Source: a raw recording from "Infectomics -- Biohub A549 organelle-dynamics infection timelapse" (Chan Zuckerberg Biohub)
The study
Live A549 human lung adenocarcinoma cells carrying fluorescent reporters are imaged in 3D over time on Mantis, a combined label-free and light-sheet fluorescence microscope. With this marker, 81 fields were filmed in each of three wells: uninfected (B2), dengue virus at MOI 5 (B3) and Zika virus at MOI 5 (B4).

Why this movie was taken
It is one field of the dengue well, recorded as part of this collection and not chosen for what it shows. Left panel: fluorescence, green = CAAX-mScarlet (plasma membrane), magenta = H2B-IFP (nucleus). Right panel: label-free phase of the same field, one plane. 11 frames, 120 min apart, from 5 h to 25 h after infection (taking the archive's 'hours post perturbation' as the first frame); 0.260 µm per pixel. No channel reports which cells are infected. Fluorescence is a projection that may not span the cells' whole depth, shown with gamma 0.7 and fixed contrast; the brightest parts can saturate. Bleaching, drift and focus were not corrected. Fields of one well can overlap, so they are not independent replicates.

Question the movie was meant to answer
What, if anything, changes in the cells' membranes, nuclei, shape, position or number over these 20 h in the dengue well, and does it differ from the uninfected and Zika wells?

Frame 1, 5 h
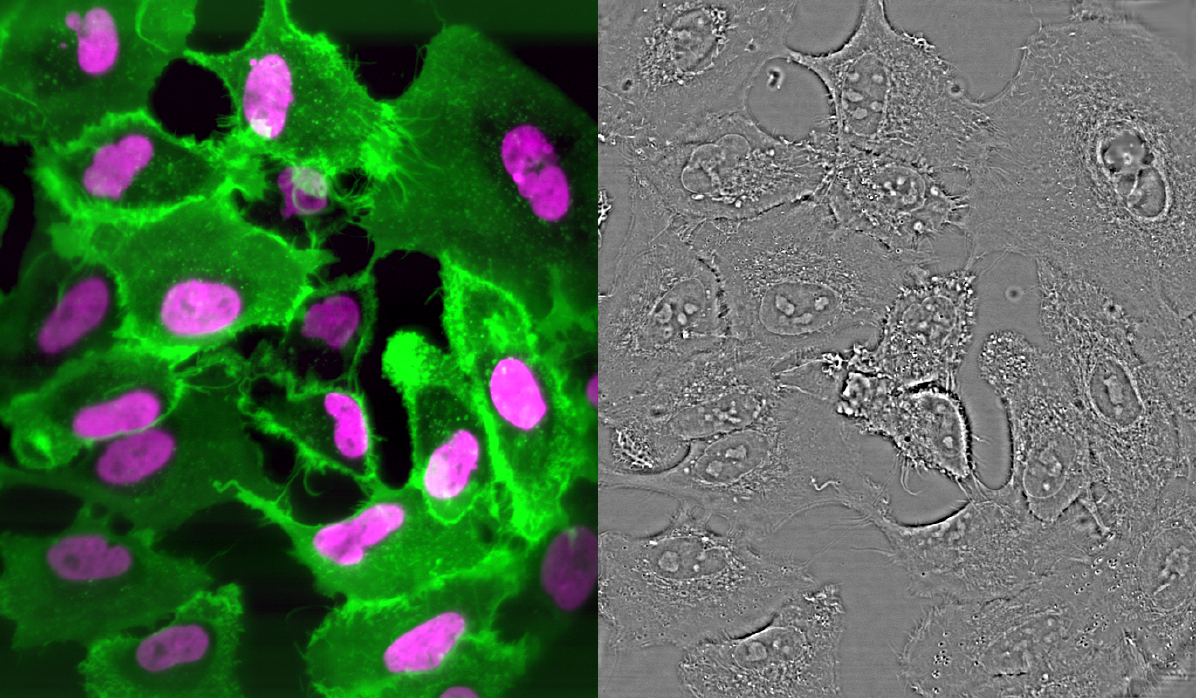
These A549 cells form a loose, subconfluent epithelial sheet, each flattened on the substrate and joined to its neighbours by thin, spiky margins. CAAX-mScarlet, anchored by a lipid tail to the inner face of the plasma membrane, outlines edges, filopodia and internal membrane puncta. H2B-IFP marks chromatin, and phase adds nucleoli and cytoplasmic granules. Dengue virus enters by endocytosis, fuses in acidified endosomes and copies its RNA on remodelled ER. Neither reporter sees those steps, so the experiment can only ask whether they later alter cell shape, adhesion, nuclei or survival.

At 5 h, other work would place infection around entry and early translation, mostly before new virions are released. The roughly twenty cells look largely viable: they are spread, with smooth interphase nuclei, clear nucleoli and no mitotic figures. Several nuclei are lobed, and the very large, spread cell has a double-lobed nucleus or two nuclei, perhaps from failed division; such variation is common in A549 cells. Near the central gaps, two cells are narrower with strong phase edges, and thin fibres span the bare substrate, suggesting contraction or migration. A neighbour carries a membrane-rich lobe, probably a ruffled protrusion. None of this can be assigned to dengue, because infected cells are unmarked and this is the starting state.

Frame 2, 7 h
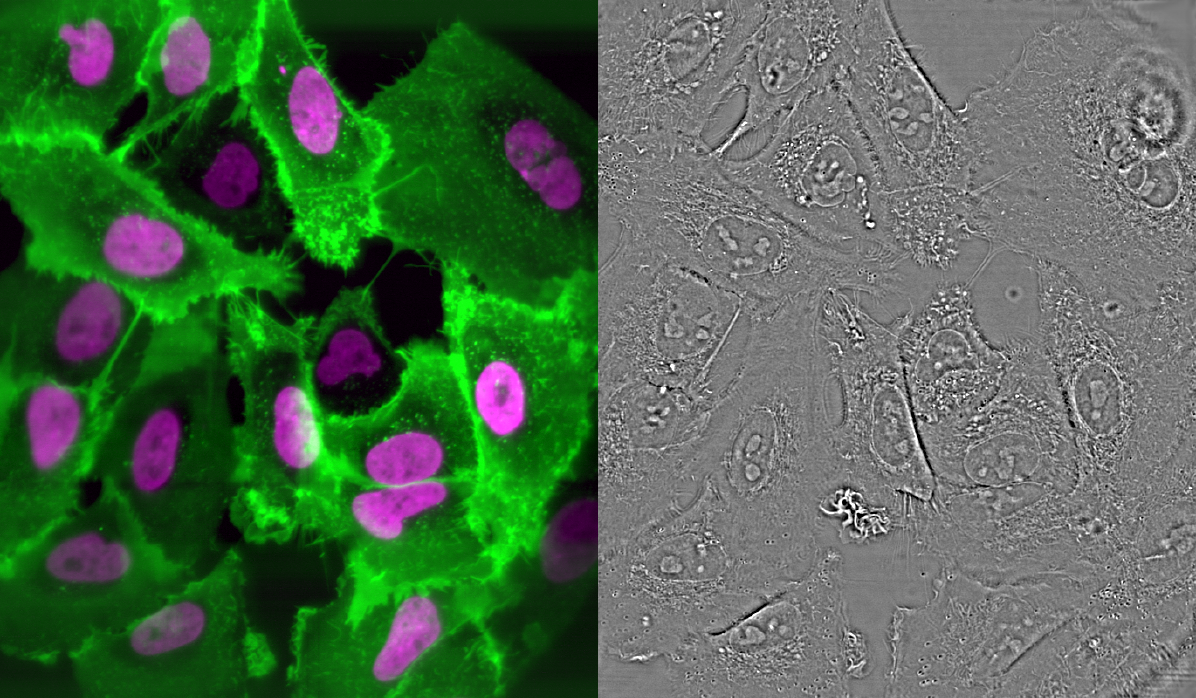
The sheet is rearranging by migration and spreading, and individual cells change neighbours while staying broadly attached. Matching across 2 h is tentative, but several nuclei appear to have shifted by about a nuclear length. The two narrow, strongly edged cells by the central gaps now look flatter, which favours reversible contraction during migration over early death. A third, brighter cell has pushed a CAAX-rich, ruffled front into open substrate, probably through actin-driven protrusion. A small H2B-positive body, probably a micronucleus, lies about 13 µm from its nucleus, on the side away from that front. The membrane-rich lobe has gone and its likely owner is spread more widely, consistent with a transient protrusion.

Two nuclei now lie side by side, but a membrane boundary separates them and they match cells already present, so this is contact rather than division. H2B shows no condensed or fragmented nuclei. The round body over the giant cell in phase lacks a clear fluorescent counterpart; it could be a loose cell or debris above the layer. Such motility is ordinary for subconfluent A549 cells, so nothing here points to dengue.

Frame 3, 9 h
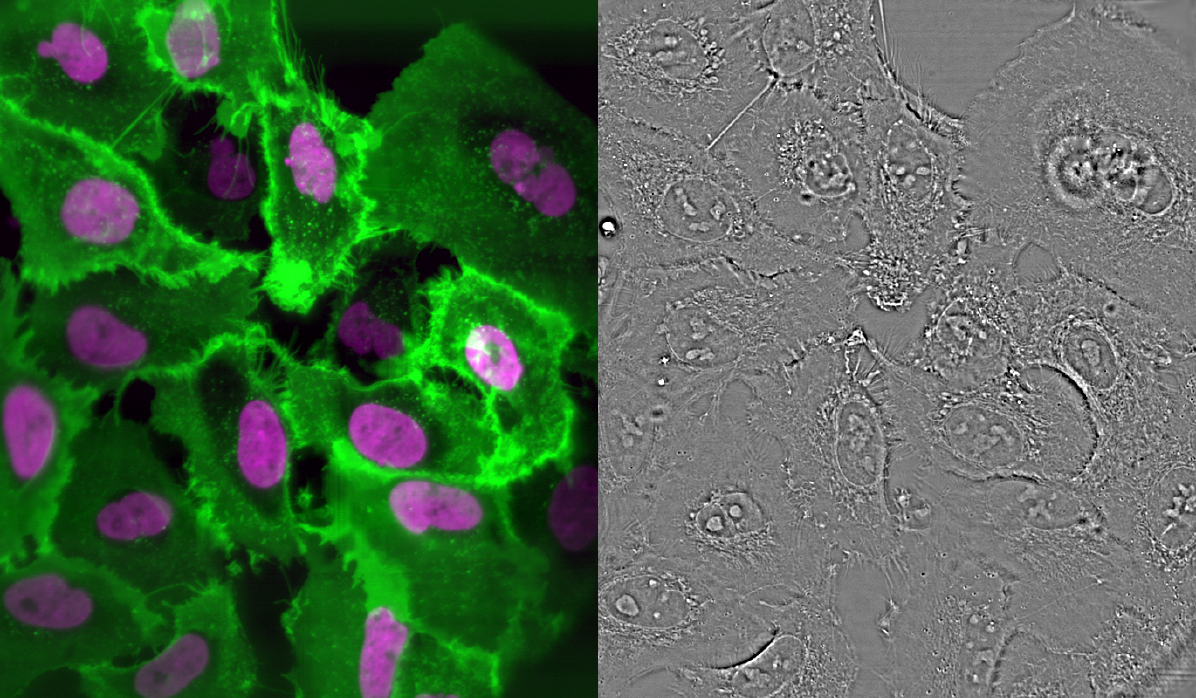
The cells are closing the central opening by crawling and spreading into it, without any division. The same 18 or so nuclei can be matched to the previous frame, all in interphase. The cell with the ruffled front keeps its polarity: its nucleus has followed the front by roughly 13 µm, and CAAX-mScarlet is now concentrated in a dense leading lobe, probably piled-up ruffles over an actin-driven front. Its micronucleus, which trailed at 7 h, now lies beside the nucleus. The weakly labelled cell with the lobed nucleus has shifted into the gap and extended a very thin lamella.

The two apposed nuclei have separated, with a CAAX-rich seam between their cells, which supports two neighbours passing each other. The cell beside them looks more compact, and CAAX signal overlies part of its nucleus; in a projection this could be a dorsal fold or an overlapping neighbour. The folded membrane at the lower end of the narrow cell has mostly gone, through ruffle resorption or tail retraction.

Nuclei remain intact and cells adherent, so no cytopathic effect is visible. Early replication could be under way unseen.

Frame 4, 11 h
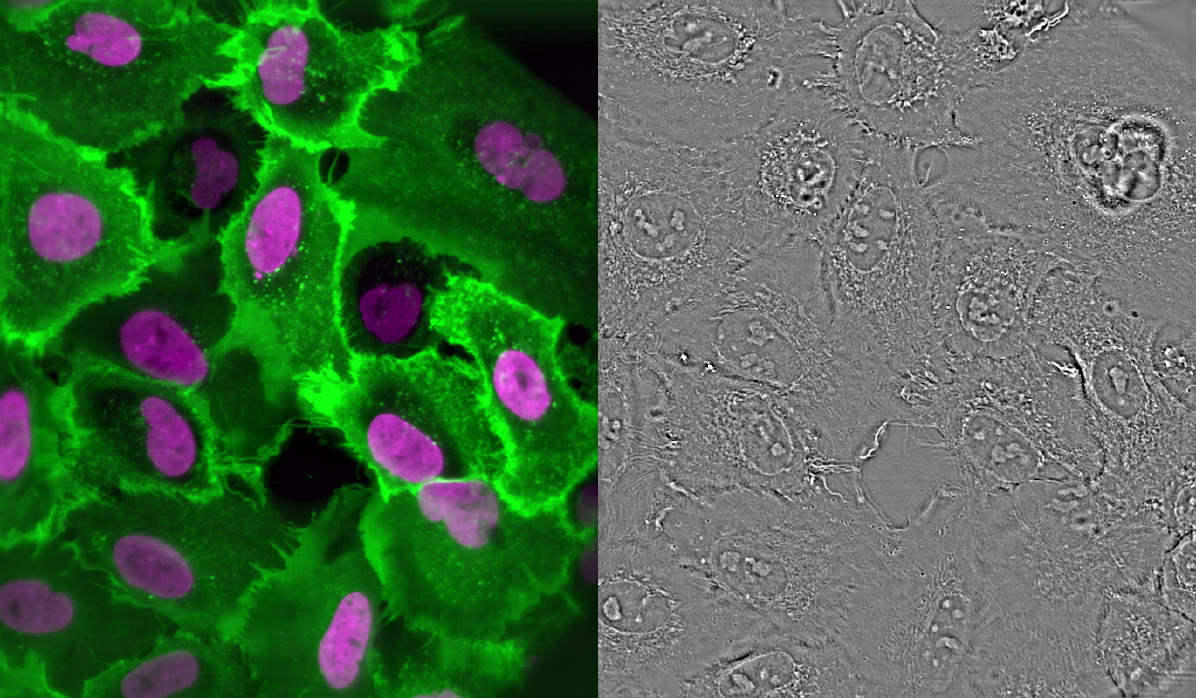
The cells are still trading places, so the central opening has been filled while a new one has opened. The cell with the ruffled front migrated into it, its nucleus following by about 20 µm, and its dense CAAX lobe has flattened into a broad lamella, as expected when ruffles spread. Its micronucleus now leads, about 12 µm ahead of the nucleus, so the two move independently. The new bare patch lies where an elongated nucleus sat at 9 h; its owner probably moved sideways about 24 µm, although two neighbours make that match uncertain. Fibres at the margins suggest retraction.

The compact cell has spread and lost the CAAX signal over its nucleus, favouring a transient fold or overlap. Nearby, a notched nucleus has become heart-shaped against its neighbour's, with a membrane-rich seam between, probably deformed by crowding.

The refractile body remains over the giant cell's nucleus, so it may be attached or intracellular rather than loose debris. H2B shows neither division nor fragmentation, so no dengue effect is identifiable.

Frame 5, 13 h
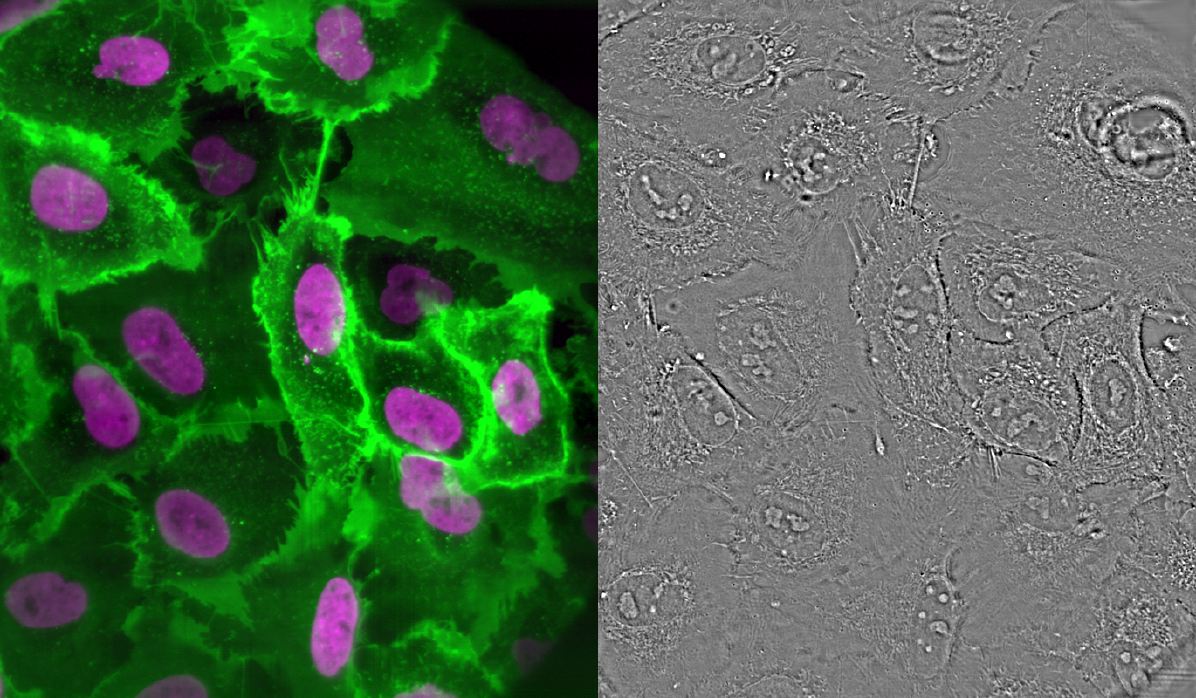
The sheet has closed its newest gap, again through migration rather than division. The micronucleated cell is still crawling the same way: its nucleus has moved roughly 24 µm, and the micronucleus has kept about 13 µm ahead of it, which supports the match. The cell has elongated, extending a lamella toward the former gap, while its rear remains tethered to the cell behind by a straight, CAAX-rich strand, probably a retraction fibre held by lingering adhesion.

Beside it, two cells have become more compact, with intense CAAX borders and strong phase edges, consistent with contraction or crowding. The heart-shaped nucleus next to them is now more deeply notched, supporting mechanical deformation, although overlying membrane obscures part of it.

The refractile body over the giant cell has shifted with the nucleus, strengthening the case for attachment or internalisation. H2B shows no mitosis or apoptotic fragmentation. A micronucleus is common in chromosomally unstable A549 cells, so nothing identifies a dengue effect.

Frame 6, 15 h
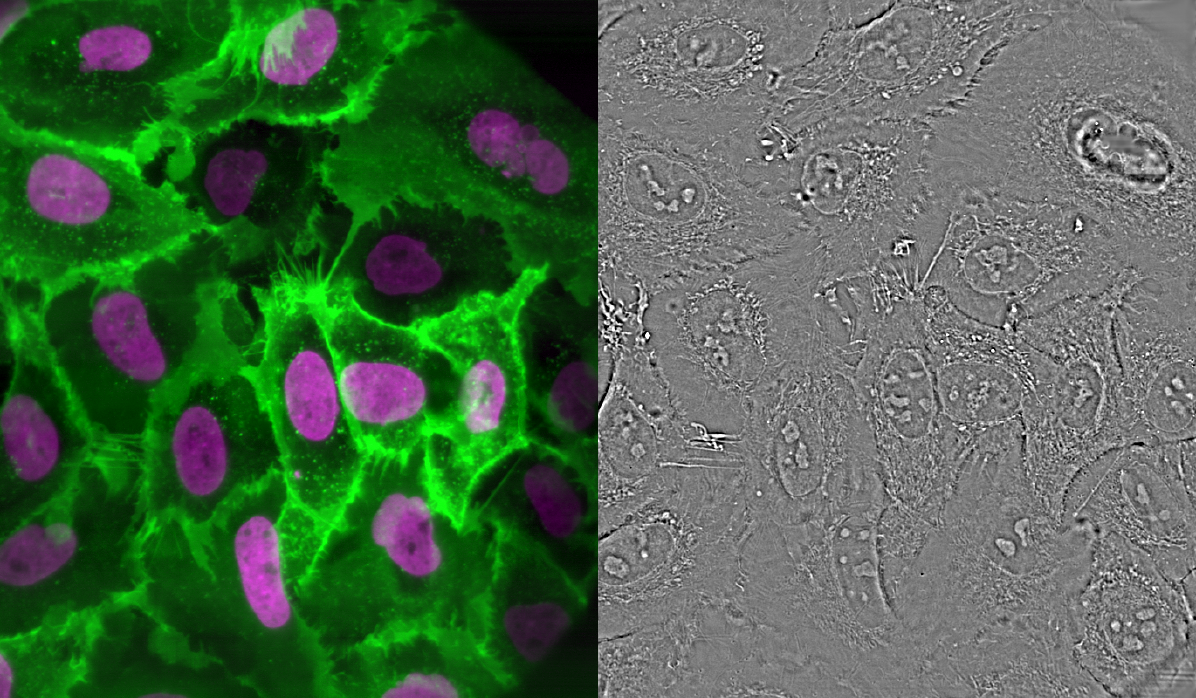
The crowded middle of the sheet is being remodelled by traction, as cells pull past one another. The micronucleated cell keeps crawling the same way: its nucleus has advanced about 22 µm, and its rear has drawn in behind a fan of CAAX-rich retraction fibres that includes a long strand. The micronucleus has moved farther from the nucleus, to about 20 µm, so the two are probably not physically joined.

One neighbour has come alongside, its nucleus blunted against their shared seam. The heart-shaped nucleus has moved away and become less notched, supporting reversible mechanical deformation. The compact cell on the far side is now drawn into points, probably by contraction between remaining adhesions. Other cells nearby have separated, leaving parallel fibres.

Over the giant cell, strong phase contrast now stretches across both nuclei without a matching CAAX or H2B signal, so a separate body lying above the projected depth remains possible. Nuclei newly seen at the margin probably entered by migration. With no mitosis or apoptotic fragmentation, dengue need not explain these changes.

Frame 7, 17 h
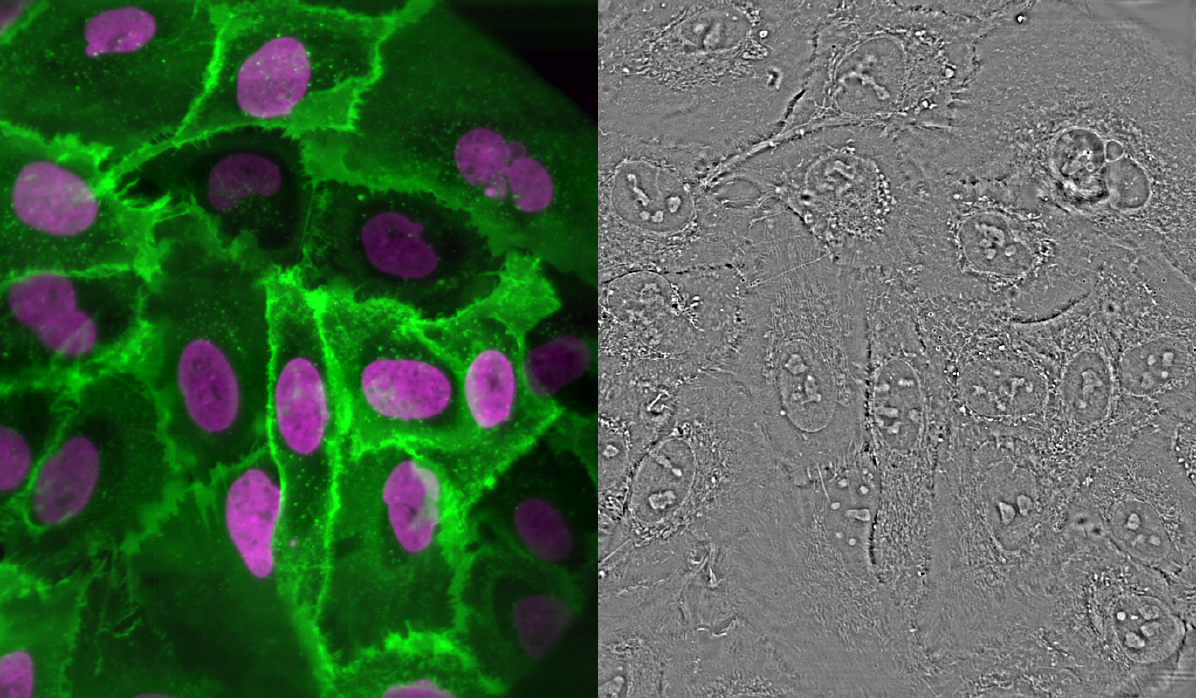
The crowded cells are now aligning and sliding along one another. The micronucleated cell has stretched into a narrow strip with parallel CAAX-rich borders, and its rear fan of retraction fibres has largely gone, as expected when old adhesions release. Its front still extends, but the nucleus has moved only about 3 µm, while the micronucleus has been carried about 18 µm forward, strengthening the case that they are separate. A bright neighbouring nucleus has moved roughly 14 µm the opposite way and bent against their seam, probably squeezed by the shared edge.

The compact cell has spread and lost its points, so its contraction was reversible. Farther from the group, a bean-shaped nucleus has probably shifted about 20 µm and become two-lobed; deformation or overlap seems likelier than unseen mitosis.

In the giant cell, strong phase contrast now sits over one nucleus only, still without an H2B or CAAX counterpart, which favours a separate body resting on it. With no condensed or fragmented chromatin visible, no dengue effect is identifiable.

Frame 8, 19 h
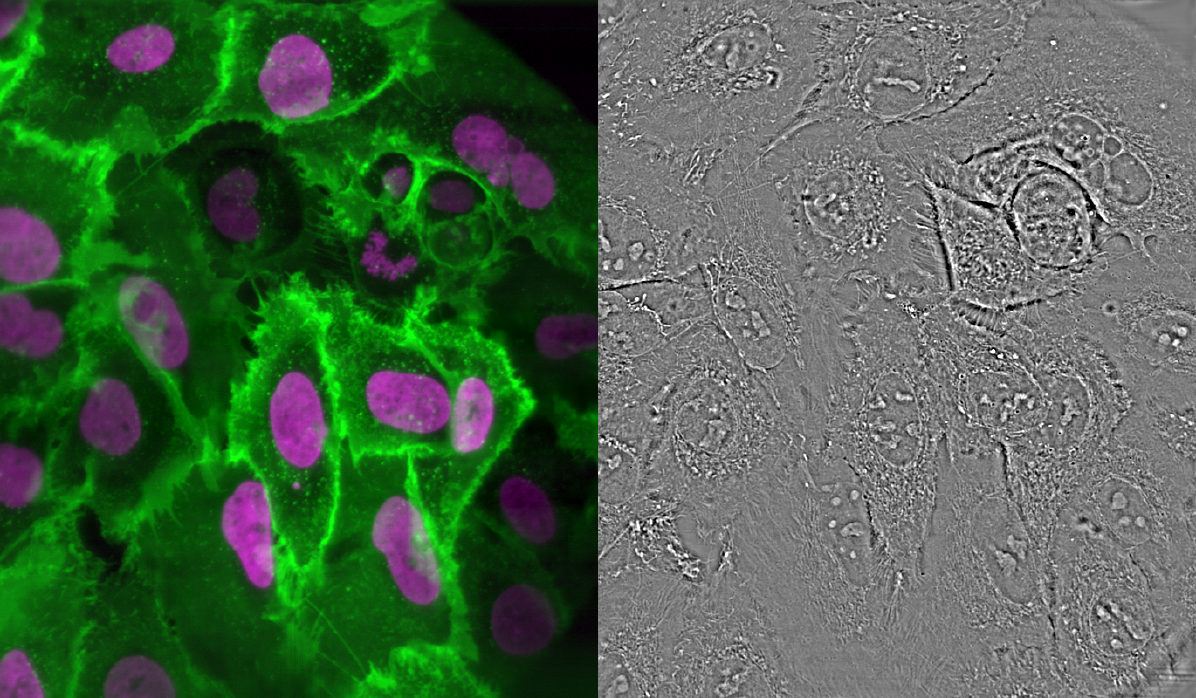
The sheet has its first clear mitosis. In the weakly labelled cell above the crowded group, the notched nucleus has been replaced by a horseshoe of condensed chromatin with individual arms showing in H2B, most likely a prometaphase ring seen near its pole. Apoptotic chromatin would more likely form smooth clumps. The cell is now bordered by fine retraction fibres and strong phase edges, consistent with partial mitotic rounding. At least this cell still cycles, though its infection status is unknown.

Beside it, three rounded, CAAX-lined compartments have appeared next to the giant cell. Two of them are stacked inside one strong phase ring about 25 µm across and share a straight membrane. Two enclose smooth, uncondensed H2B bodies and the third a barely detectable one, which argues against death. They are probably rounded cells partly above the projected depth. The refractile body may have moved here and be settling, since strong contrast has left the giant nucleus.

The micronucleated cell has withdrawn its long front by roughly 17 µm and broadened behind, carrying the micronucleus about 15 µm back toward the nucleus. Its polarity may be reversing. Nothing here is specific to dengue.

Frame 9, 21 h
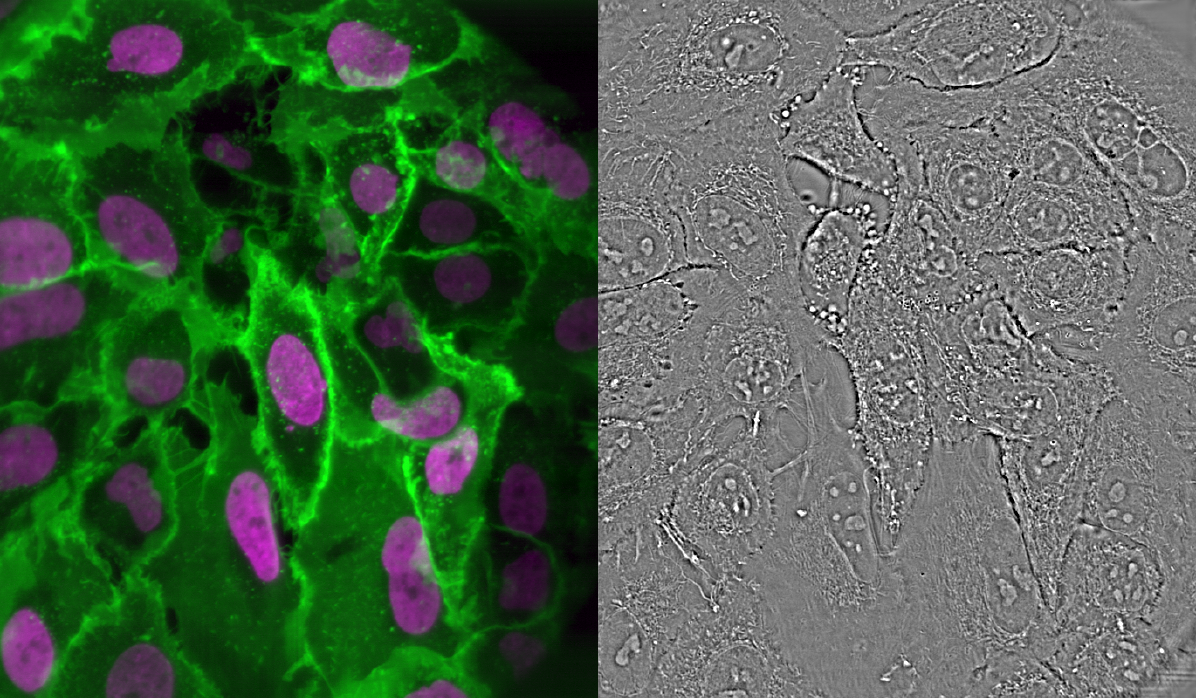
The patch around the earlier mitosis has gained cells, partly by division and partly as rounded cells spread: about five nuclei or H2B bodies have become about eight, mostly small. The condensed horseshoe has gone, and two weakly labelled, lobed nuclei now lie near its place, so that cell has probably divided and its daughters' nuclei may be re-forming. The similar, weakly labelled round nuclei that share a straight CAAX-rich border fit the two stacked compartments of 19 h, which already held uncondensed nuclei; they are therefore not this mitosis's daughters. Two brighter round nuclei each hold about as much H2B as the whole mitotic cell did at 17 h, so they probably also came from rounded cells settling out of the space above the projected depth.

Nearby, two small, dim nuclei replace the second notched one, in narrow cells with beaded phase edges on either side of a gap; recent division is plausible, but shrinkage or early damage cannot be excluded. One neighbour's nucleus has bent around a lobed-nucleus cell.

The micronucleated cell's nucleus has moved back roughly 10 µm and its opposite end now tapers forward, supporting reversed polarity. Proliferation continues in the dengue well, but infection in these cells remains unknown.

